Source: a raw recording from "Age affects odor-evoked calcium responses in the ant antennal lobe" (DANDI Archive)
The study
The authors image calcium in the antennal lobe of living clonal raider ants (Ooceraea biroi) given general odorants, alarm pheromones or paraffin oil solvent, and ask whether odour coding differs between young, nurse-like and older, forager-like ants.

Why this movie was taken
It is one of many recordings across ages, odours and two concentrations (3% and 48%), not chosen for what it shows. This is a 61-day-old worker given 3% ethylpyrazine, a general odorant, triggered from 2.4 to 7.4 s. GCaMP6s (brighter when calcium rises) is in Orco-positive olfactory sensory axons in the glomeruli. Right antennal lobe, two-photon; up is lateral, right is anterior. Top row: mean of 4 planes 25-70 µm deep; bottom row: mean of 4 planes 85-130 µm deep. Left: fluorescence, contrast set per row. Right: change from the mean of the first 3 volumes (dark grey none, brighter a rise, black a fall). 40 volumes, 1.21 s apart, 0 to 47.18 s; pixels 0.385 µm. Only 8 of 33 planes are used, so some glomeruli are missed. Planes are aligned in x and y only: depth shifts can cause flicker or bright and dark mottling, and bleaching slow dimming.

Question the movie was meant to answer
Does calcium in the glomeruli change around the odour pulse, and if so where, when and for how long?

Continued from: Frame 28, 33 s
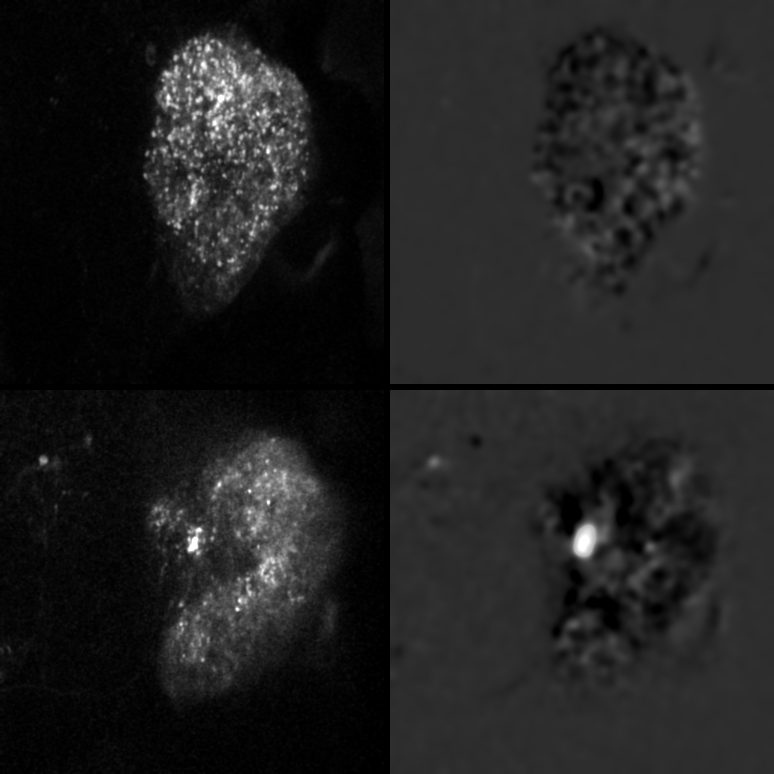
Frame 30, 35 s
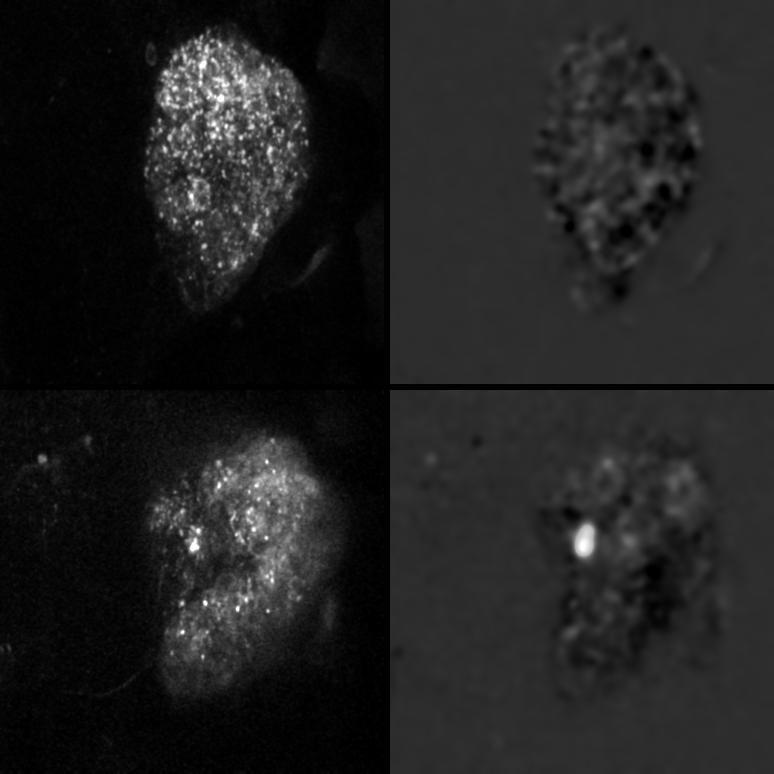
The posterior deep glomerulus still holds raised presynaptic calcium about 24 s after its rise began and nearly 28 s after the trigger ended, so its axons probably keep firing, but less than before. Its terminals stay on the same site while the lobe partly settles at 34 s, when superficial mottling nearly disappears. They then stand about 2.7 times above their resting brightness, lower than the 2.9 to 3.2 seen with similarly settled tissue at 22 and 29 s, so calcium is slowly falling. At 35 s the tissue shifts again and the upper part of the glomerulus looks narrower and dimmer. Because the posteromedial process sharpens again, as it did at 30 s, a different slice through the terminals may exaggerate this last step.

The same movement probably produces the faint rings in the lateral deep lobe, which may be the rims of whole glomeruli entering the sampled planes. The anterolateral rise takes on a hollow outline with them, yet its site stays 12 to 17% above rest. The dark neighbour shrinks with this shift, much as it vanished at 30 s, which again favours displacement over inhibition.

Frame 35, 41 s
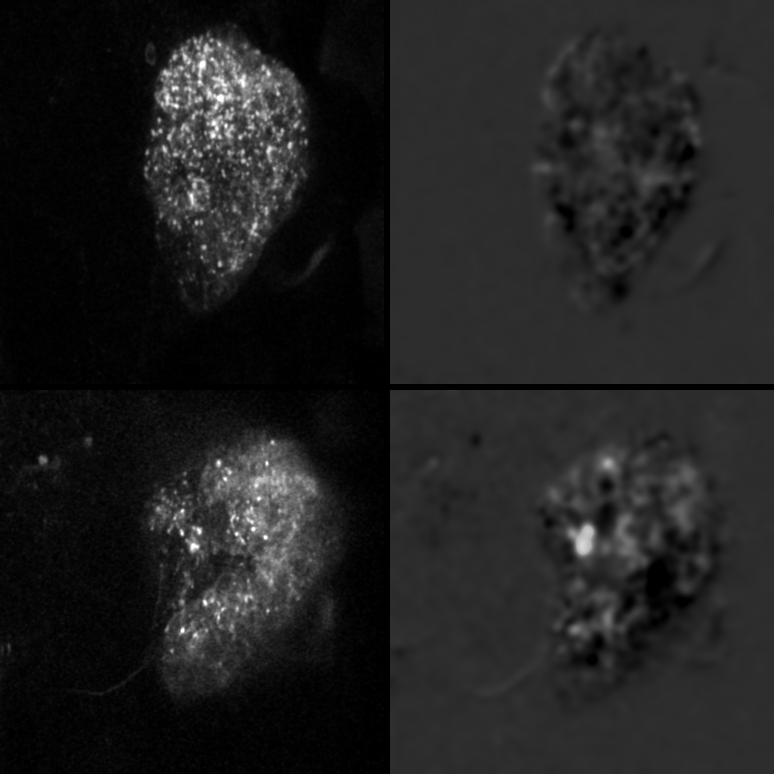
The posterior deep glomerulus still has raised presynaptic calcium about 30 s after its rise began and nearly 34 s after the trigger ended, but it is now clearly coming down. It is compact and bright at 36 and 38 s, about 2.5 times rest, then becomes two-lobed at 39 s as the deep lobe jumps again. The posteromedial process sharpens and mottling spreads, as at 30 s, but this time the tissue stays displaced through 41 s. The new outline is therefore probably another slice through the same terminals. In this same displaced position the glomerulus stood at about 2.9 times rest at 30 s, but only 2.4 at 39 s and 2.1 at 41 s. The axons are probably firing less, with calcium extrusion gaining; the rest of the lobe dims by only a few per cent, so bleaching cannot account for this.

The dark neighbour is strong at 36 and 38 s and gone by 39 s, so it depends on tissue position, and inhibition is not needed to explain it. The anterolateral rise is a compact patch at 36 to 38 s and stays 15 to 20% above rest on its site as mottling spreads around it, supporting a weakly active second glomerulus. Superficial mottling peaks at 38 s and eases, without a lasting response.

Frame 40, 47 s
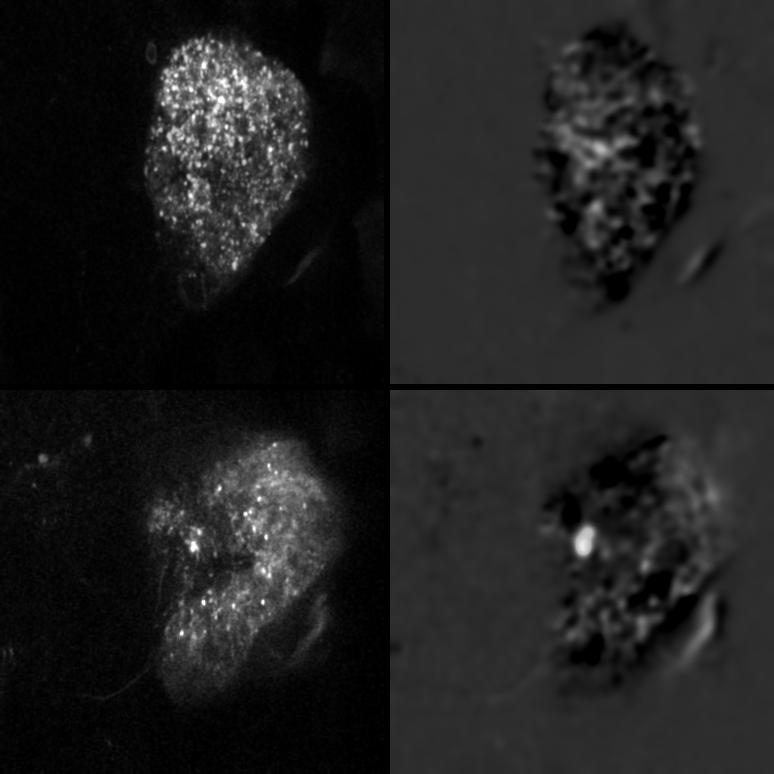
The posterior deep glomerulus still holds raised presynaptic calcium when the recording ends, about 36 s after its rise began and nearly 40 s after the trigger. Its terminals keep their site and two-lobed outline from 41 to 46 s and look more compact at 47 s. Their brightness wavers between about 2.0 and 2.4 times rest with no further trend, roughly half of the peak rise at 24 s. Calcium has therefore partly recovered and then held, so some firing probably continues, but its late start and incomplete recovery leave the link to ethylpyrazine unproven.

At 47 s the deep lobe jumps again: the structure beyond its anteromedial edge brightens, the posteromedial process fades, and the dark neighbour returns with this new tissue position, again favouring displacement over inhibition. The scattered lateral rises give way to darkening within that one volume, too fast for strong calcium rises to decay, so they were moved tissue. The anterolateral patch does not vanish with them: its site stays about 15% above rest, the mark of a weak but lasting second response. Superficial mottling, strong from 45 s, forms no lasting glomerular patch.

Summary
Olfactory sensory axons carry odour information from the antenna into the antennal lobe, where axons sharing a receptor generally converge on one glomerulus. Firing admits calcium into their terminals and drives transmitter release; GCaMP6s reports that calcium. The lobe was at rest at 0 s, and no glomerulus responded convincingly during the odour trigger (2.4 to 7.4 s). Two sites then rose in the deep lobe. A weak anterolateral patch rose from about 10 s and stayed 10 to 25% above rest to the end. One compact posterior glomerulus, beside the dim core, rose between 10 and 11 s, climbed until 21 to 24 s to about 3.3 times rest, then declined slowly; by 41 to 47 s it kept roughly half of its peak rise. The decline appears when the tissue sits in matching positions (30 and 41 s), and the rest of the lobe dims by only about 5%, so neither a depth shift nor bleaching explains it. Such a long rise probably needs continued firing. The lobe moved repeatedly, strongly at 7, 30, 39 and 47 s; most other light and dark patches changed with that movement.

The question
This movie answers the question partly. Calcium rises strongly in one posterior deep glomerulus from about 11 s, 2.5 to 3.5 s after the trigger ended, and weakly in an anterolateral one from about 10 s; neither returns to baseline by 47 s. No convincing superficial response appears. Other recordings of this ant separate the two. In its other 3% ethylpyrazine trial the anterolateral site rises again, by 30 to 45% from about 9 to 10 s, and it does not rise with 3% propionic acid, so this weak response probably is driven by ethylpyrazine arriving late. The posterior glomerulus does not rise in that ethylpyrazine trial, where it was already bright at the start, and it rises by about 45% with propionic acid. Its large rise here therefore cannot be credited to ethylpyrazine. No solvent trial was compared, and unsampled planes and movement could hide other weak responses.

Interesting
1. The brightest glomerulus is the least tied to the odour. It starts late, lasts over 36 s and behaves differently in each recording of this ant. Its neurons may fire in long spontaneous bouts, or respond broadly and stay active. Calcium outlasting an odour is known in Drosophila sensory axon terminals (PMC5960692), though that does not explain this case. I am confident of the time course, not the cause. Repeated odour, solvent and no-stimulus trials, with long baselines, would separate these.

2. The faint anterolateral glomerulus may be the real ethylpyrazine signal. It keeps its site through every tissue shift, has nearly the same delay in two trials, and another 61-day-old ant shows a sustained anterolateral rise from about 10 s, although a third shows none clearly. I am fairly sure it is real in this ant, less sure it is the same glomerulus across ants. All 33 planes, more concentrations and odour measured at the antenna would test this and explain the delay.

3. A dark patch beside the posterior glomerulus often accompanies it (17, 24, 33 and 47 s). It could reflect presynaptic inhibition between glomeruli, but it was already dark at 7 s, before the glomerulus rose, and it vanished with tissue shifts at 30 and 39 s, so displacement is likelier. Depth-corrected imaging with a calcium-insensitive marker, then blocking GABA receptors, would test this.

